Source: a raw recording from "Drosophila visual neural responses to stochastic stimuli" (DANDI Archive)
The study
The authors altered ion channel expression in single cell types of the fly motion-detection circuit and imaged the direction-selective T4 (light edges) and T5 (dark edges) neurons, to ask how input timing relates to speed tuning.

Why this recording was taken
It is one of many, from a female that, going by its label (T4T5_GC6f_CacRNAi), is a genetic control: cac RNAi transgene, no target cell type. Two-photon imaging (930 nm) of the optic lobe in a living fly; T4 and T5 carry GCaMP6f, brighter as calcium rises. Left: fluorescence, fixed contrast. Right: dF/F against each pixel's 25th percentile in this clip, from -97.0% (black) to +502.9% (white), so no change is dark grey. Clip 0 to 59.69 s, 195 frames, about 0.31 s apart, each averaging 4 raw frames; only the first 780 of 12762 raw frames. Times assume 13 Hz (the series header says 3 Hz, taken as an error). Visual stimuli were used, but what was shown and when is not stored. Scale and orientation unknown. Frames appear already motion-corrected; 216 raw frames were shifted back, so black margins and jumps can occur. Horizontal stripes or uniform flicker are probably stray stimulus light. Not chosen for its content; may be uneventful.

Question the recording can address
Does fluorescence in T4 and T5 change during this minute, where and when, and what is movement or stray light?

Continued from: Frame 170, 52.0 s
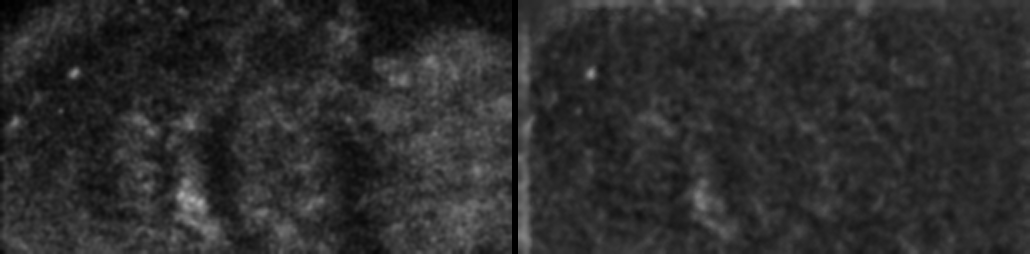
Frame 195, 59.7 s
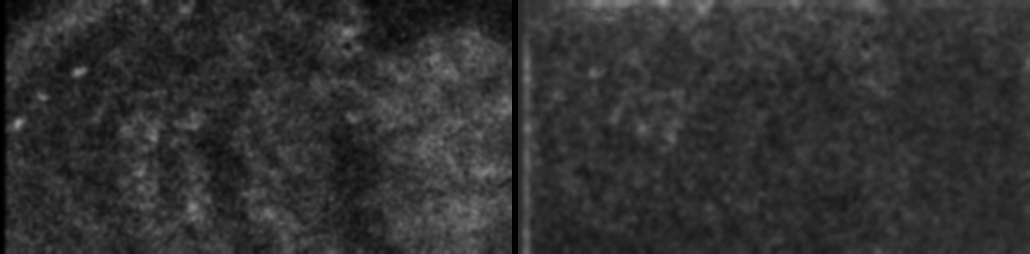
The T4/T5 processes return to near baseline after the fourth wave, and no further wave appears. The inner band's end stays bright in place, forms a clear ring by 53.2 s, dims by 56.0 s and is almost gone by 57.2 s. GCaMP6f would usually clear faster after a single response, so this again favours labelled structure drifting through focus, with sustained calcium possible.

At 58.5 s weak patches appear near several band ends. By 59.7 s a faint cluster lies in the outer band, too weak to separate from movement, since the marginal spots shift and lose dF/F. From about 59 s the stray light starts to rise again in gaps and neuropil alike, so a further light edge may be beginning as the clip ends.

The four waves began about 11–13 s apart, two along the outer band toward the field edge and then two along the inner band away from it. The first and third accompany brightening of the stray light, the second and fourth its dimming. This favours light and dark edges sweeping first one way and then the opposite way, driving T4 and T5 in alternation. The broad neuropil shows little beyond that light, perhaps because its processes respond weakly or view another part of the field.

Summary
T4 and T5 neurons signal the direction of moving light and dark edges. In other work each samples a small part of the visual field, T4 prefers brightness increments and T5 decrements, and cells preferring the same direction share one of four lobula plate layers [PMC5582866]. GCaMP6f reports the resulting calcium.

For most of this minute the labelled processes stay near baseline. Four brief calcium waves interrupt this, at about 11.1–13.5, 23.7–25.5, 35.1–36.6 and 46.8–49.8 s. In each, a compact group brightens strongly, processes farther along take over within fractions of a second, and the earlier group dims as GCaMP6f decays. The first two run along the outer band toward one field edge; the last two run along the adjacent inner band the opposite way. The wide band beside the broad neuropil joins all four, usually more weakly.

A slower, uniform change lies beneath. Brightness rises at about 9–13 and 34.8–38 s, stays high, and falls at about 21–25 and 48–51 s, equally in dark gaps and neuropil. This is probably stray light from the stimulus screen, and it gives the missing timing: waves one and three accompany brightening, two and four dimming. The circuit is probably responding to light and dark edges sweeping in opposite directions, with the cac RNAi transgene apparently inactive.

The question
Largely yes. T4/T5 fluorescence very probably changes through calcium in the four waves, whose peaks travel much farther than the marginal spots move. Four other control flies respond at nearly the same times, about 12, 24, 33–36 and 47–48 s, and one with a similar view shows the same reversal, so movement of this brain cannot be the cause. The tissue-wide steps are stray light: they add a nearly constant amount everywhere and lift dF/F by roughly a quarter to two-fifths even where nothing responds. Missing strips, such as at 20.3 and 27.1 s, are motion correction. The branched structure at 20.0 and 45.2 s and the rings at 21.5 and 51.4–53.2 s are more likely focus changes. The mild rise in the bands at 0.3–3.1 s stays ambiguous. The exact stimulus, speed tuning and any effect of cac cannot be established without stimulus records and RNAi-active flies.

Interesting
1. The reversal switches bands: outer for one direction, inner for the other. This is what neighbouring lobula plate layers with opposite preferences would do, such as the upward and downward layers 3 and 4. I am confident of the switch, but unsure which layers these are. Edges in four known directions, with layers marked anatomically, would decide.

2. Each band answers once while the light rises and once while it falls. T4 and T5 terminals of the same preference may lie intermingled in one band, T4 driving waves one and three and T5 two and four. The pairing with light is clear; the cell types are inferred. Labelling T4 or T5 alone would test it.

3. The broad neuropil shows little or nothing beyond the stray light in all four waves. It might hold dendrites with weaker or dispersed signals, or view another part of the field. The absence of a wave is clear, but a small response hidden under the light is possible. Shielding the detector, or subtracting light from unlabelled tissue, would reveal one.

